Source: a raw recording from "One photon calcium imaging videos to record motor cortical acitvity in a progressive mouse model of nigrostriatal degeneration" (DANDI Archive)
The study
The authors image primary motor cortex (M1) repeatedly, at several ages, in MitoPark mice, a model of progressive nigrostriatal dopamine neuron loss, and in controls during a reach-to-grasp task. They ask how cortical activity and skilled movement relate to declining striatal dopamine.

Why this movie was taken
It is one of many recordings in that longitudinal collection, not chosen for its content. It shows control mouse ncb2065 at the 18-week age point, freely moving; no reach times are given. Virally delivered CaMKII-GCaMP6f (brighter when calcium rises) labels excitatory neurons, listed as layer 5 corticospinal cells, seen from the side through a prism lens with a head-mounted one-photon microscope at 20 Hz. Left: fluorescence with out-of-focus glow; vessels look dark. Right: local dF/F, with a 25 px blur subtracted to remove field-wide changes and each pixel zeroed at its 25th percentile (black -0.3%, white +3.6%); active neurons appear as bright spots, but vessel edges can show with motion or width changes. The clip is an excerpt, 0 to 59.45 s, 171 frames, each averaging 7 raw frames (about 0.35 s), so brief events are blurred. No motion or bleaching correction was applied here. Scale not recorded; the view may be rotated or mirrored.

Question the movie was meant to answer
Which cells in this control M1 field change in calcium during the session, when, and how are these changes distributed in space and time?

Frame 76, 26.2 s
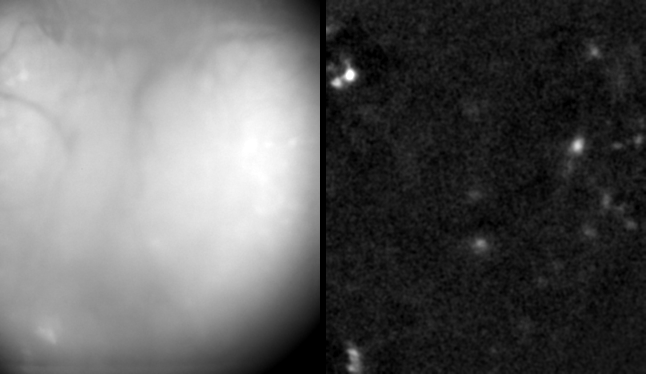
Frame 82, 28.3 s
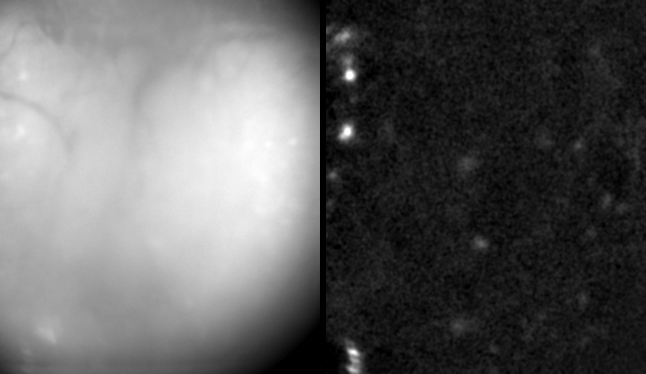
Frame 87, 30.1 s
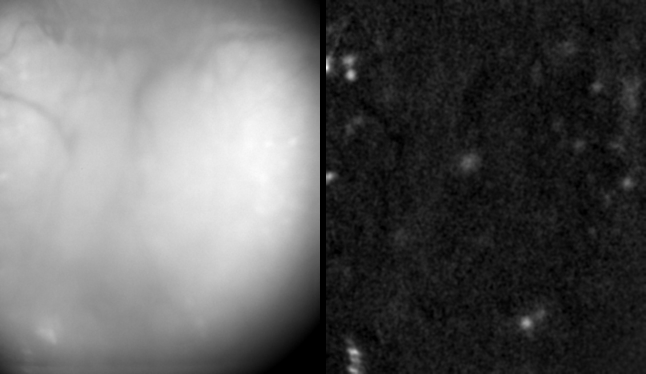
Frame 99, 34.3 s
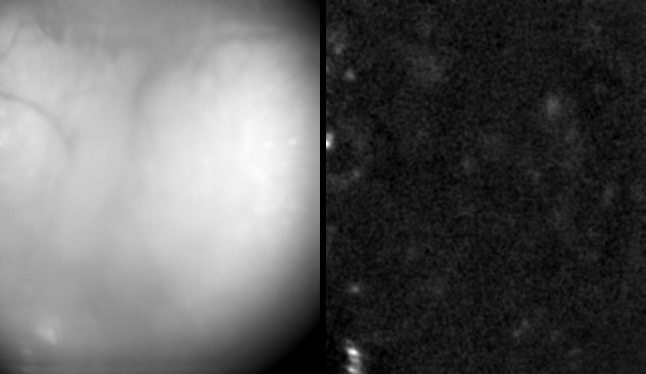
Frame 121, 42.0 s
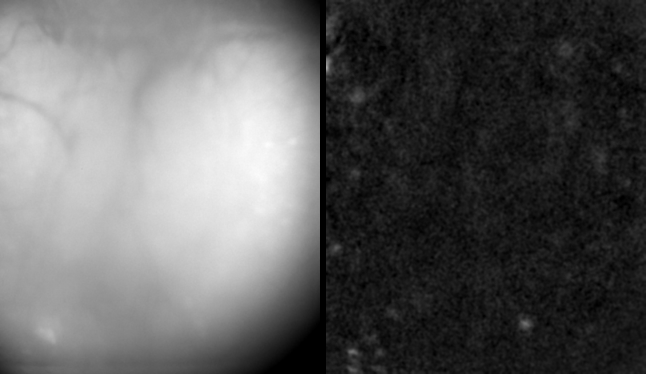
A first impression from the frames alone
One probable neuron holds raised calcium for about 20 s, straight through a population lull. Seen: the stacked source rises slowly from 24.1 s, is bright from 26 to 35 s, brightens again while most other cells are quiet near 33.6-34.3 s, then fades until about 45 s. Its stacked parts keep step, and most other bouts in the clip last 1-5 s. Known: GCaMP6f clears far faster than this after a single burst. Inference: prolonged firing, a slow calcium load or poor clearance in one cell, possibly a stressed or over-expressing one. Glia or slow focus drift at the margin are alternatives. That it ignores the lull is hard to explain by shared drive.

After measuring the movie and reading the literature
One edge-of-view cell stays calcium-lit for 15 seconds
In one healthy mouse, a spot at the edge of the motor-cortex view (probably one nerve cell plus its optical copy) stayed bright for about 15 seconds, and what is probably the same cell did so for about 10 seconds two weeks earlier, but whether it fired for long or only cleared calcium slowly cannot be told.

The test that would settle the cause came out against settling it. Simulated at this movie's averaging, firing that tapers off with normal GCaMP6f clearance falls with an apparent 3.7-3.8 s, as the real source does (3.8-4.1 s); slow clearance with an abrupt stop gives 3.4 s. So prolonged firing and sluggish calcium handling cannot be separated here.

What is seen is solid but small: one source, one event. At the lower-left margin it rises at about 24 s, stays above half-maximum for 15 s (frames 74-116) and is near baseline by 46-47 s. It appears in the fluorescence panel and is unchanged by registration. Averaging to 0.35 s cannot create it and the excerpt does not cut it, though averaging may hide transients. Excluding its duplicate, 16 of 16 other lower-margin sources in this movie last 0.7-3.2 s, so the margin alone does not make long events.

The stack is probably one cell and an optical copy: the main lobes keep step at r 0.98-1.00, and four other margin sources have time-locked copies across nearly the same line, though some margin sources have none.

Its half-width is the longest of 831 detected sources in six movies, but another source in the field reaches 14.7 s and other movies reach 9-12 s. Its slow fall is 4th of 45 bright sources in its own movie, so slow, not singular.

It recurs in 1 of 5 other movies, the only one from this mouse. Applying the field offset from vessels and other cells places it about 3 px from a 16-week source with that movie's longest half-width, 10.1 s. Among 17 bright matched sources it has the slowest fall and longest half-width at both ages. I chose it after seeing it, identity is inferred from position, and the 16-week fall depends on threshold (2.0-3.0 s). Without it, persistence of kinetics across the other 16 pairs is not significant (p 0.058 and 0.17).

The lull argument is weak: active sources dip from a median of 15 to 7-13 of 115, and the source neither follows nor opposes the population.

I favour a long, tapering bout in one neuron (about 45%), then slow calcium handling or indicator load (35%), glia (8%), overlapping sources (8%). Cell type and health are untested. Ultralong events under prolonged GCaMP expression are described in culture (PMC9699699). The source preprint does not describe this in the passages read; its 10 s median subtraction, imitated here, leaves 44 of 178 grey levels. What is new is only one probable cell seen at two ages.

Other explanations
1. Slow calcium handling in one cell (poor clearance, heavy indicator load, nuclear filling), about 35%. For: slowest fall and longest FWHM of 17 bright matched sources at both ages. Against: simulation does not require it; fall at 16 weeks is 2.0-3.2 s depending on threshold and window; 4 other bright sources in this field fall at >=2.9 s, so it is not singular; no histology.
2. Glia, about 8%. For: slow rise and fall. Against: CaMKII promoter, compact spot. Not excluded.
3. Several overlapping or out-of-focus cells summed, about 8%. For: marginal optics. Against: main lobes r 0.98-1.00.
4. Motion or focus, about 2%: unchanged after registration; residual focus change cannot be fully excluded.
5. Processing: averaging 7 frames (0.35 s) cannot make a 15 s event; the excerpt does not truncate it; percentile zeroing and blur subtraction are excluded because the fluorescence panel shows it. Averaging may hide discrete transients on the plateau. About 1%.
6. Shared population drive: not supported (fast r -0.17, p 0.80; slow r -0.35). But not following one modest dip needs no special mechanism.

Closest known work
PMC9699699 (GCaMP-X, eLife 2022; opened, passages read), nearest: cortical neurons with prolonged GCaMP6m expression in culture occasionally show calcium spikes of 'ultralong lasting duration', FWHM up to about 10-fold wider than GCaMP-X; nuclear filling rises 8-13 weeks after injection in vivo. Same: unusually wide single-neuron events under long viral expression. Differs: GCaMP6m, culture for the long events. Left as new: only one position-matched source in one freely moving mouse with a long event at two ages; cause unknown.
PMC11265795 (opened, passages read): viral GCaMP plateau-like activity in travelling hippocampal waves, none in neocortex; here one stationary source.
PMC5904127 (abstract only): GCaMP perturbs L-type channels; mechanism only.
PMC5604087 (abstract only): brief epileptiform events, different.
PMC11630621 (abstract only): plateau potentials and persistent firing in rat prefrontal slices; fits prolonged firing, other preparation.
PMC13252005: source study, opened; not reported in the passages read.

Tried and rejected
- Motion/focus: registered and re-extracted; event unchanged.
- Stack as several cells: duplication across a line in other margin sources.
- Slow clearance as demonstrated by slow falls: rejected by simulation; tapering firing mimics it. My first draft leaned on this too heavily.
- 'Only 4% are this slow' as rarity: in its own field it is 4th of 45.
- 'Ignores the lull' as special: modest dip, no tie to the population either way.
- General two-week stability of kinetics: 31 pairs (wrong offsets average 8, max 19): autocorrelation width rho 0.29, p 0.12; FWHM rho 0.36, p 0.046; 17 bright pairs: fall rho 0.57, p 0.017, FWHM rho 0.48, p 0.052; without target 0.48 (p 0.058) and 0.36 (p 0.17). Suggestive; not claimed.
- 18.9 s fall in another movie: not interpreted.
- Searches found no match in freely moving M1.

